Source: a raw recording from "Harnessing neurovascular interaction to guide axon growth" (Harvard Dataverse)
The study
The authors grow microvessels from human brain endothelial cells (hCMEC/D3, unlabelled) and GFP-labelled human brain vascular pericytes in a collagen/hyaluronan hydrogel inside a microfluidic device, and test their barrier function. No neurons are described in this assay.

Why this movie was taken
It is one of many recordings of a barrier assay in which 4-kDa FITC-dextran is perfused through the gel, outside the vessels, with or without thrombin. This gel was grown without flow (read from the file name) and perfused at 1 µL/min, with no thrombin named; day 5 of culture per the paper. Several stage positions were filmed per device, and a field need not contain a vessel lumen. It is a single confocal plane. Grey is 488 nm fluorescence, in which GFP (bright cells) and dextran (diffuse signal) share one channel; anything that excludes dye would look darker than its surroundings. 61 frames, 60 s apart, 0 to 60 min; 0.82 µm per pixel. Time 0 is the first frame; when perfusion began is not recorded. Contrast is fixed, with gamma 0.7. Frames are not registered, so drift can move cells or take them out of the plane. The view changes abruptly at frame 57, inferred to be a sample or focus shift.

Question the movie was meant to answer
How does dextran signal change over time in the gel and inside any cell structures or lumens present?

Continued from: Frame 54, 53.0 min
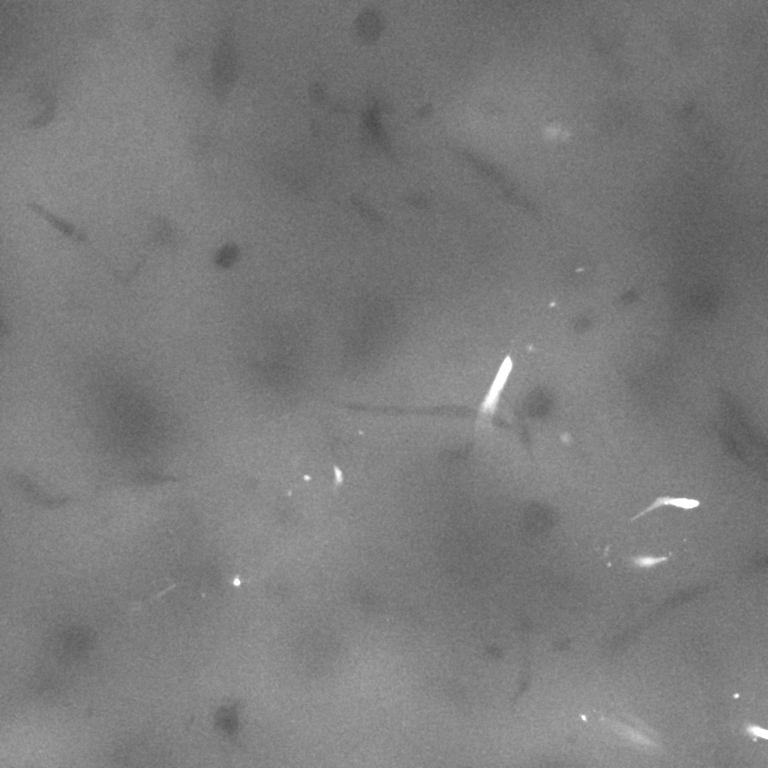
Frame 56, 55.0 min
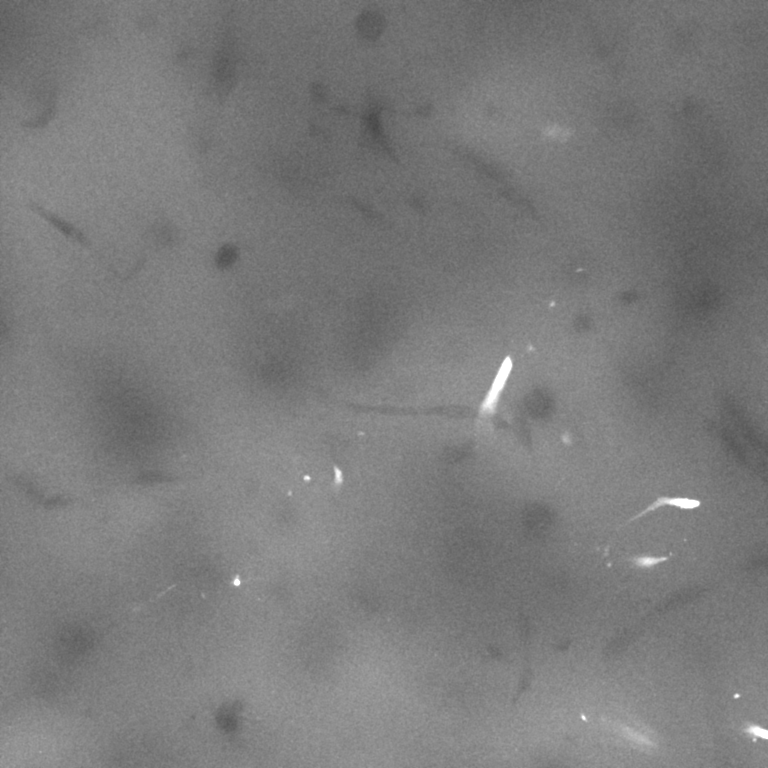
The gel stays at its dextran plateau, and the rounded bodies go on excluding tracer, so neither the supply nor the cells' membrane barrier visibly changes in these two minutes.

The unlabelled cells also hold their form. The dark body at upper centre has a tail and faint side arms toward neighbouring rounded bodies, as it did before, suggesting an endothelial cell with several processes, perhaps linked to those neighbours. The cord's far end continues faintly for roughly 30 µm, bending away from the pericyte. Nearer the pericyte the cord is slightly wider, about 10 µm across, but evenly dark with no paler core, so no lumen is resolved there.

The right-hand pericyte's process tip again varies near the limit of detection. With no wider change in any cell, this gives no evidence of growth or retraction. An interval this quiet fits a loaded gel whose cells are not responding visibly on a scale of minutes.

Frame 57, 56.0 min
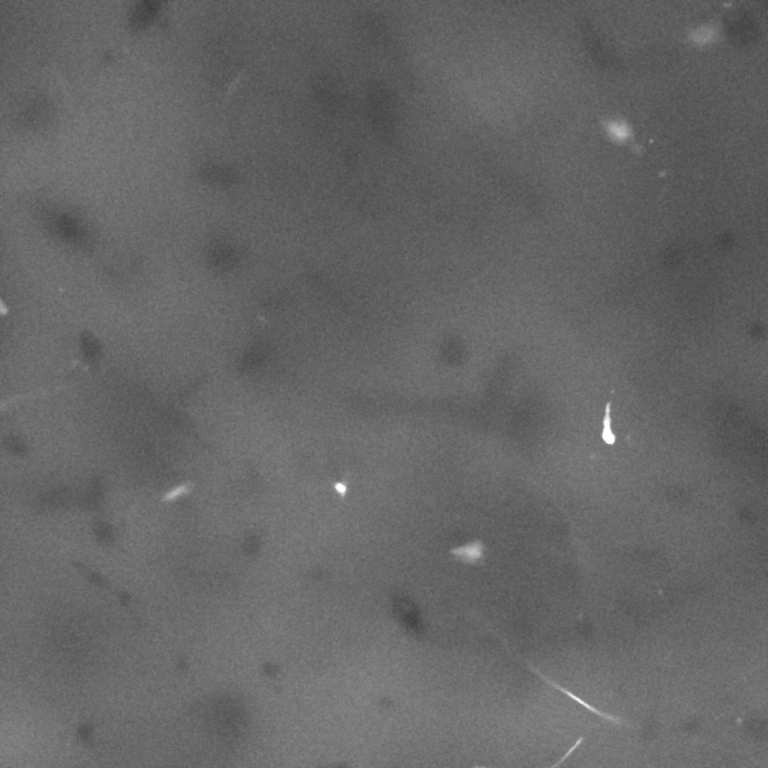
The imaging plane has jumped to another depth, so the gel now shows a different set of cells; this is not a one-minute biological response. The cord, the V's upper-left body and the rounded body below it persist as broad, soft shadows in place, which argues against a sideways move. The long pericyte's bright GFP leaves no haze; where it lay there is instead a shadow about 15% darker than its surroundings. A shadow outlasting fluorescence suggests that cells, labelled or not, are weakening light passing through them, probably from between the objective and this plane. Some broad dark areas in earlier notes may likewise be shadows rather than tracer exclusion.

Other pericytes come into view: a compact one with a short process, and a thin process roughly 110 µm long at lower right. Newly sharp dark bodies show that cells exclude dextran here too. One, near the bottom centre, has a faintly paler spot, which is too weak to call a lumen.

The matrix is about a quarter dimmer. So abrupt a drop, together with the change of cells, fits depth rather than dextran washout, so this signal cannot continue the earlier time course.

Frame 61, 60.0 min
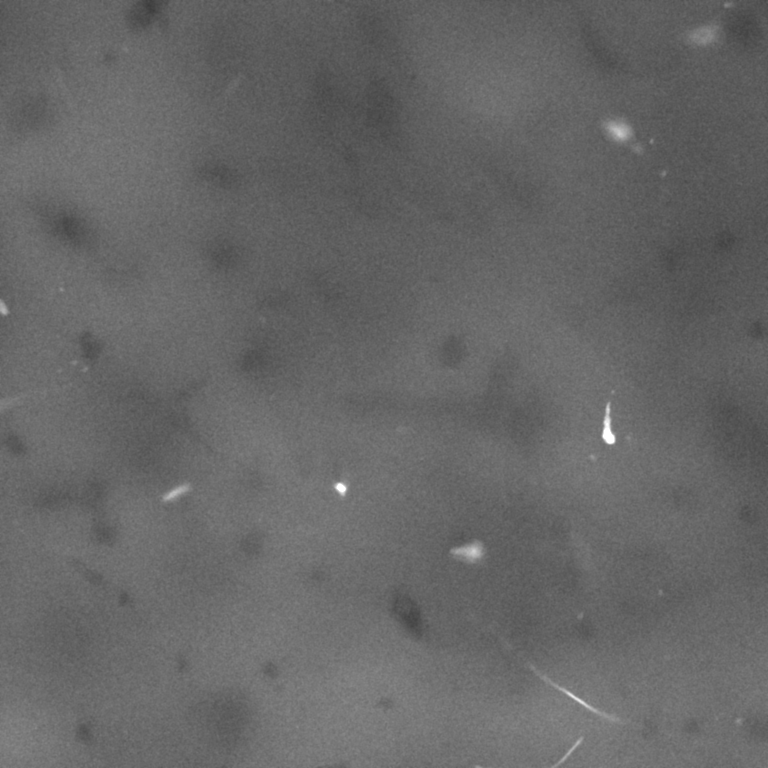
The gel and cells at this new depth stay essentially unchanged for four minutes. The matrix signal holds steady after its one-minute drop, supporting a depth effect over dextran washout, which should have continued.

The unlabelled bodies still exclude tracer. The paler spot in the one near the bottom centre persists without clearly brightening, so it is probably real structure. A small lumen, a gap between adjoining cells or uneven cell thickness could each explain it, and it gives no evidence of filling. The compact pericyte and the long process at lower right keep their form. A short pericyte at left sharpens while a thin dark strand below it blurs, which fits slight residual focus drift.

Over the hour, dextran loaded the gel fastest between 2 and 5 min, as the gel was pushed aside and then partly sprang back. Loading slowed from then on but continued, reaching a plateau only at about 43–45 min, while many cells remained dark. With no confirmed lumen, this field shows tracer delivery and cellular exclusion, but cannot measure endothelial barrier function.

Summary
GFP pericytes and unlabelled cells, probably brain endothelial cells, share a collagen/hyaluronan gel. The assay floods the matrix with 4-kDa dextran, which hydrated gel admits but intact membranes and sealed endothelium should resist. At 0 min the gel held little tracer. Loading was fastest from 2 to 5 min, strongest toward the lower left, and reached the whole field faster than diffusion from one side should allow. Between 2 and 3 min the gel was pushed about 6 µm away from the entry side, unevenly, and from 5 to 8 min it sprang back about 4 µm as loading slowed. A fluid surge would explain both, though flow was not recorded. Loading then tapered but continued to about 43–45 min. As the matrix brightened, it revealed rounded bodies, process-bearing cells and a cord crossing a pericyte. The in-focus bodies stayed darker than the gel through 55 min. Pericytes showed no clear migration or contraction, and most of their apparent process loss fits slow focus drift, which settled by about 45 min. By 56 min the view had jumped to another depth, where other dark cells also excluded dextran, with little change to 60 min.

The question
The movie answers this partly. For the gel the answer is clear in shape: relative to its plateau, the signal was about 40% at 5 min, 54% at 8, 68% at 13, 79% at 21, 88% at 29 and 95% at 37, then flat from about 43–45 to 55 min. Focus drift may add slightly to the late rise. Absolute concentration is not given, and the frames from 56 min cannot extend that curve because they show another depth. For cell structures, rounded bodies keep nearly constant contrast from about 5 to 55 min (about 74% of the surrounding signal for the one beside the long pericyte) without visible filling, which fits membrane exclusion with out-of-focus dextran above and below; some broad shadows may be optical. For lumens there is no answer. None was confirmed, and the paler gap at the right edge stayed at about 85% of the matrix signal from 5–8 min on, rising in step with it rather than filling late. Endothelial permeability cannot be measured here.

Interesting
1. A pericyte crosses an unlabelled cord about 150–180 µm long (21 and 53 min). This could be early pericyte recruitment to an endothelial cord. The crossing is clear, but contact is uncertain. Z-stacks with CD31 and basement-membrane staining (collagen IV, laminin) would test it.

2. Many unlabelled cells appear rounded and separate, with only a few short cords. Network assembly may be incomplete in this gel grown without flow, though one plane can make connected cells look isolated, and some could be pericytes lacking GFP. My confidence is low. Whole-gel imaging with CD31, a pericyte marker and a viability dye, compared with flow-grown gels, would tell.

3. A dark body at the new depth holds a paler spot (56–60 min). It could be a nascent lumen, a gap between cells or a thin region. It is probably real structure, but its identity is very uncertain. A membrane dye, podocalyxin staining for an apical surface and a z-stack with a second-colour dextran could separate these.

4. The gel shifts and partly recoils during the fastest loading (2–8 min). The motion is clear and uneven across the field, so gel strain is likelier than a stage step; a pressure surge as its cause is a guess. Cells would then feel a brief push as well as tracer. Recording pump pressure and tracking beads in the gel would test it.

